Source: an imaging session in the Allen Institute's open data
# The picture picks the cells, and their volume swings with movement: visual cortex on its first day with eight new scenes

The mouse in this session sat still most of the time and licked too eagerly. She was supposed to lick only when a flashing picture changed, yet about 660 times she licked when it had not, usually with one flick of the tongue that earned nothing. Those mistakes expose something about her primary visual cortex. Just after a false lick, its upper-layer excitatory cells answered the same unchanged picture 1.8 times as strongly. Less than a second later the boost was gone, and the cells then dipped below normal.

Which cells responded depended on the picture, and that assignment largely held from the first minutes. How strongly they responded depended on what the mouse was doing almost as much as on whether the picture had changed.

## The circuit and the experiment

Excitatory neurons in layer 2/3 of primary visual cortex combine visual input from layer 4 with input from their neighbours, from other cortical areas and from the brain's arousal systems. They pass the result on to higher visual areas. Here 522 of them, 175 µm deep in a patch about 350 by 400 µm, were imaged for 75 minutes in a 14-week-old female, head-fixed on a running disc. They carried GCaMP6s, a slow calcium indicator that brightens when a cell fires.

A natural picture flashed for 0.25 s every 0.75 s and repeated until another replaced it. Licking at the replacement earned water, and licking early postponed it. Occasionally a flash was skipped. The mouse had learned the task on other pictures and had never seen these eight. In the hour she met each about 21 times, in runs of flashes called visits below. She caught 141 of 163 changes (87%) and ran during only 10% of flashes, mostly early on. Five minutes of grey screen came before and after the task, and a short film, shown ten times, closed the session.

The cells began responding about 80 ms after a picture appeared. Response sizes below are population averages of fluorescence, only a rough guide to firing rates. They are relative to a "quiet repeat": the same picture, at a similar time in the session, on its ninth or later flash, with no running, licking or eye jump. Ranges and error bars are 95% confidence intervals unless stated. Glow from surrounding axons and dendrites has been subtracted from each cell.

## Responses swell and then dip around each false lick

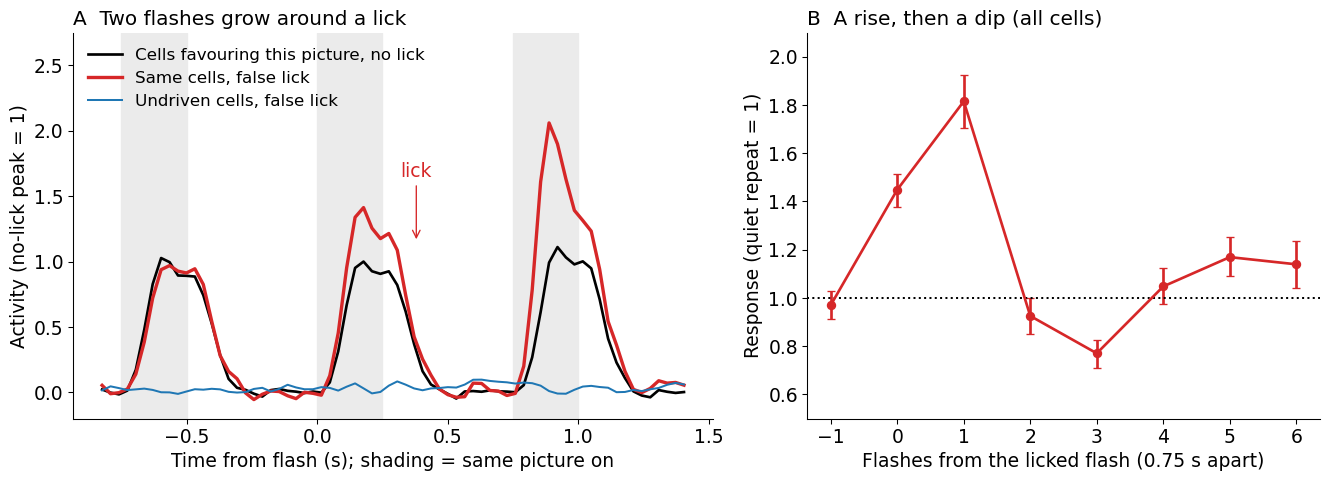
The flash before a false lick drew an ordinary response (0.97). The flash at which the mouse licked drew 1.45 times the quiet response, and the next flash drew 1.81 (1.72–1.92, from 346 cases). The one after that was back at 0.93. The third, about two seconds after the lick, fell to 0.77 (0.71–0.83), and the fourth had recovered. Since she licked about every four seconds, the circuit spent much of the hour somewhere in this cycle.

The boost mainly amplified what the picture was already driving. It appeared for all eight pictures, in every third of the session, and in 89% of the 166 most strongly tuned cells. Cells that favoured the picture on screen gained about thirty times as much signal as cells it did not drive. On 18 occasions the flash after a lick happened to be skipped, and the tuned cells then stayed silent.

These licks brought no water, and running and rapid eye jumps were excluded. The boost was still 1.7 in the third of cases with the steadiest eye, and 1.8 in the third with the least brain movement. The pupil did widen, by about 5%, but it peaked 1.6 s after the licked flash, when the boost was already over. Licking was not special, though: flashes near an eye jump, with no lick, were enlarged just as much.

The rise began before the tongue arrived. Against unlicked flashes at the same delay from the previous lick, responses were 1.4 times larger within 0.1–0.2 s of picture onset, whereas contact with the spout came at about 0.38 s. A chance large response may have prompted the lick, or preparing to lick may have enlarged the response. The brain itself began to shift at about 0.15 s, so the timing cannot settle which.

The likely source is a brief arousal or motor signal that makes driven cells more responsive. In other work, cholinergic and noradrenergic axons across cortex become active with whisker movement and locomotion (Collins and colleagues, 2023). Stimulating cholinergic axons, however, enlarged visual responses in layer 5 and left layer 2/3 unchanged (Yogesh and Keller, 2024). Motor feedback, a boost inherited from the thalamus, or a pause in local inhibition are therefore at least as plausible. None of these inputs was recorded. The dip was no deeper after larger boosts, which argues against simple fatigue from the extra firing.

## Part of what looks like slow adaptation follows drinking

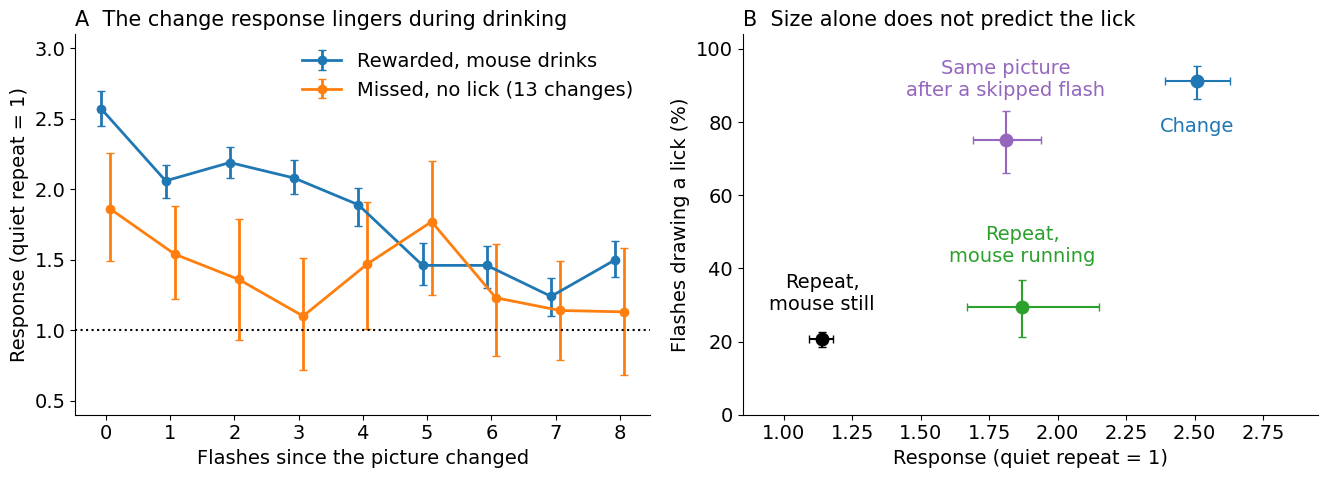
A changed picture drew about 2.6 times the quiet response, and 89% of strongly tuned cells responded more to a change than to a repeat. This is the standard result for the task. It is usually put down to adaptation: repetition weakens the pathway for one picture and leaves the others fresh.

Averaged over all changes, the response then fades across about five flashes, which invites reading three to four seconds as the time adaptation takes. But those are also the seconds in which the mouse drinks, for a median of 2.1 s. After rewarded changes, the next four flashes held at 2.0 (1.9–2.1) before dropping (panel A). The plateau lasted longer when she drank longer. The fourth and fifth repeats drew 1.9 after the longest third of drinks and 1.5 after the shortest, although the first three repeats were alike.

Missed changes still reached the cortex. The 13 that she sat through without running or licking drew 1.9 times the quiet response (1.5–2.2), and the pattern of active cells identified the new picture every time. So a change enlarges the response even without a lick. The next four flashes averaged 1.4 (1.2–1.6), falling near the quiet level by the third repeat and rebounding as she began to lick again.

Adaptation here may do most of its work in two or three flashes, with a boost linked to licking or reward holding the response up afterwards. The few misses cannot settle this. They started lower and, on average, fell by a similar proportion, as they would if she was simply less alert at those moments.

## A skipped flash fools the mouse

When a flash was skipped and she was not already licking, the mouse seldom licked during the gap (9%). When the same picture came back, she licked 67% of the time, against 18% for ordinary repeats. She did so almost as fast as for a real change, at 0.35 s against 0.33 s. Mice are known to make this error, with a published average of 42% for familiar pictures (Hu and colleagues, 2021).

The cells did not mistake the picture. Their pattern named it correctly on every return. What changed was the size of the response, which after 1.25 s of grey had climbed to 1.8 times the quiet level. It was nearly as large, at 1.7, when she did not lick. The gap itself drew almost nothing: only a handful of cells became reliably more active as it went on.

This fits the proposal of Hu and colleagues that depressed synapses hold the memory of the last picture, and that a pause lets them recover enough to imitate a change. Yet the size of this patch's response cannot alone be the trigger. Panel B compares flashes on which she had not licked recently. Returns after a gap, at 1.8, drew licks 75% of the time. Ordinary repeats during running were as large, at 1.9, and drew licks only 30% of the time. My guess is that downstream circuits react to a jump above the recent level, or discount the amplification that running brings.

## Running amplifies vision and seems to quiet the cells on grey

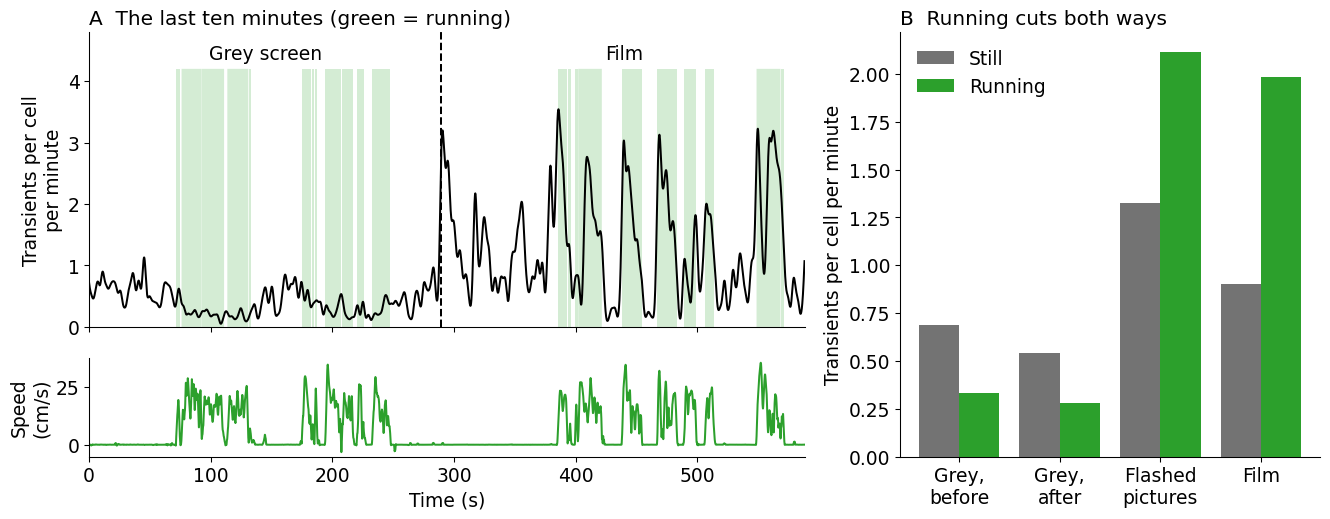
On a grey screen, calcium transients, the brief brightenings that mark bursts of firing, were half as frequent during running. The rate fell from 0.69 to 0.33 per cell per minute before the task, and from 0.54 to 0.28 after it. With something to look at, the effect reversed. Running raised the rate from 1.3 to 2.1 during flashed pictures and from 0.9 to 2.0 during the film. Matched scene by scene, film responses were 1.7 times larger during running. Part of that contrast is a lull after each bout, when for several seconds the rate fell to a third of its level before she first ran to the film (panel A).

The film thus drove less than twice the grey-screen rate in a still mouse, and about seven times in a running one. The reversal occurred within minutes, at the same average running speed of 16 cm/s, which argues against drift or shaking as its cause. A few cells ignored the hush: five produced 46% of all transients during running on grey.

The grey-screen result is the less secure half, resting on six running bouts. Before the task she often licked while standing still, and those licks more than tripled the transient rate with no picture present. Away from licks, running lowered it by at most a quarter. After the task, licks brought no such bursts and the halving held, but it was statistically marginal (p = 0.05 against time-shifted running).

Running and licking gave similar average boosts to picture responses but shared them out differently. Running more than tripled the response in 27% of strongly tuned cells and reduced it in another 27%. These differences repeated across separate visits (correlation 0.72), yet they did not predict a cell's lick boost. Even the 44 cells that running weakened were boosted by a median of 1.7 after a lick.

One explanation is that running raises both inhibition and the strength of visual input, so that weakly driven cells fall silent while well-driven cells gain. The unevenness may have a plainer cause. Running also widened the pupil by about a quarter and moved the eye, which changes what each cell sees. This session cannot separate locomotion from those companions.

## Each new picture has its own scattered group of cells

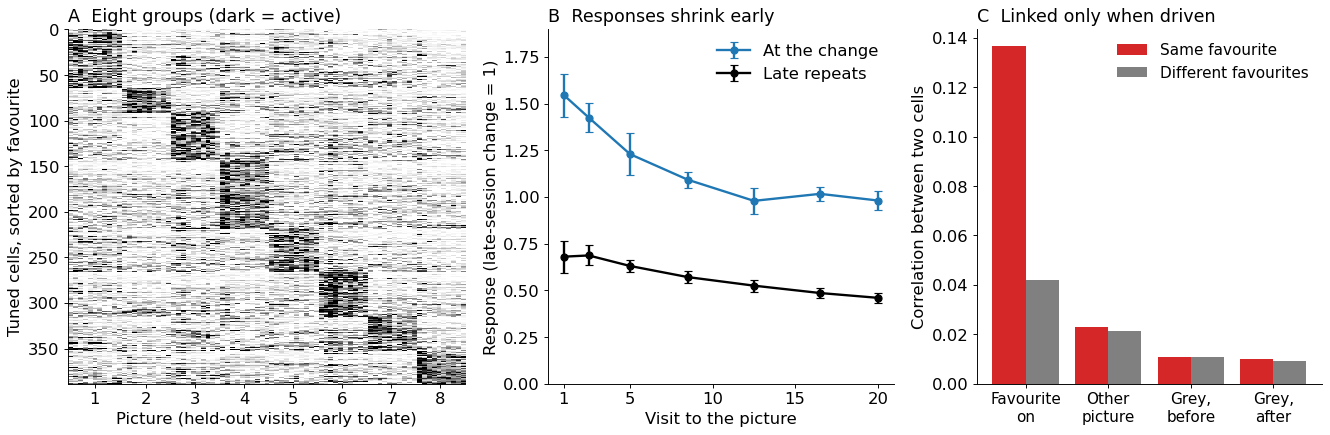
Three quarters of the cells (389) reliably preferred some pictures to others, brightening by at least 2% to their favourite. The 166 called strongly tuned exceeded 5%. Each picture was the favourite of 28 to 73 cells (panel A). On held-out visits, the second-best picture drew 44% of the response to the best. Any one flash was nonetheless a sparse event, on average brightening only 3% of cells by more than 10%. That was enough for a classifier to name the picture on 98% of held-out flashes, where chance is one in eight.

The groups were thoroughly intermingled. Cells 20–50 µm apart shared a favourite 13.8% of the time, and cells more than 200 µm apart 13.3% of the time. Only nearly touching cells were clearly more alike (18%), and at that range light from one can leak into the other. This agrees with the known salt-and-pepper layout of mouse visual cortex. Each cell's preference probably reflects the particular inputs it collects, with little contribution from its position within so small a patch.

## Responses to the new pictures shrink while preferences stay

On the first three visits to a picture, roughly the first ten minutes of the task, changes drew responses about 1.5 times their late-session size. The excess was gone by about the tenth visit (panel B; bars are standard errors). Responses to late repeats declined more steadily, by about a third over the hour. Among tuned cells, 47 weakened significantly and only 6 strengthened.

The cells mostly kept their favourites. Of the strongly tuned ones, 78% preferred the same picture in the first and last thirds of the task. Interleaved sets of visits, which measure noise with little drift, agreed only a little better, at 80%. A classifier trained on the first quarter hour still named 91% of flashes in the last. Responses to favourite and second-best pictures shrank by similar proportions, so the code became quieter without becoming much sharper.

The decline held when the mouse was still, and her hit rate stayed at 85–88%. The typical cell's resting fluorescence ended within about 1% of where it began, and the closing film evoked transients as large as the opening pictures had. The tissue did slide about 20 µm sideways, and cells that dimmed tended to lose more response (correlation 0.2), so optical drift may contribute a little.

Excitatory cells in this layer are known to respond less to long-familiar pictures than to new ones (Garrett and colleagues, 2020). The decline here may be the first step of that process, laid over selectivity that existed before the pictures were ever shown. No familiar pictures were shown for comparison, so a general waning of interest remains possible.

## The idle circuit shows no sign of rehearsing the pictures

On the grey screen, when the mouse was not running, the busiest tenth of the cells produced 73% of the transients. They were largely different cells from those the pictures drove best. The top 52 on each list had six members in common, where chance gives five, and across all cells the two kinds of activity were only weakly related (correlation 0.19).

Some of these grey-screen cells appear to be held down by vision. Three of the busiest averaged 15–25% above baseline on grey and only 2–3% during the film. Nine of the ten cells most active during skipped flashes were also among the fifteen most active on grey. What might pass for a signal that an expected picture is missing is therefore more simply explained as these cells resuming their usual activity.

Cells with the same favourite fluctuated together from flash to flash while that picture was showing, with a correlation a little above 0.1 (panel C). During other pictures they were no more linked than unrelated cells, at about 0.02. On grey they were equally unlinked, at about 0.01, both before the pictures had ever been seen and after an hour of them. The classifier never confidently found a picture in either grey period.

Similarly tuned cells in this layer are known to be preferentially connected (summarised by Muir and colleagues, 2017). Here no group was seen to ignite on its own, though the grey screen after the task held only about three minutes of waking stillness. Replay during sleep, or replay made of single spikes, would have been missed. About half of the togetherness seen during a favourite picture went with swings in the whole population's response, like those described above.

## What this adds up to

In this one patch of one mouse, the identity of the active cells was a dependable report of the picture through licks, misses, running and an hour of growing familiarity. The amount of activity was ambiguous. A caught change multiplied it by 2.6, but a missed change, running, a recent lick and a short pause each multiplied it by 1.8 or 1.9. Any circuit that detects change from the strength of this layer's response must also allow for what the animal has just done.

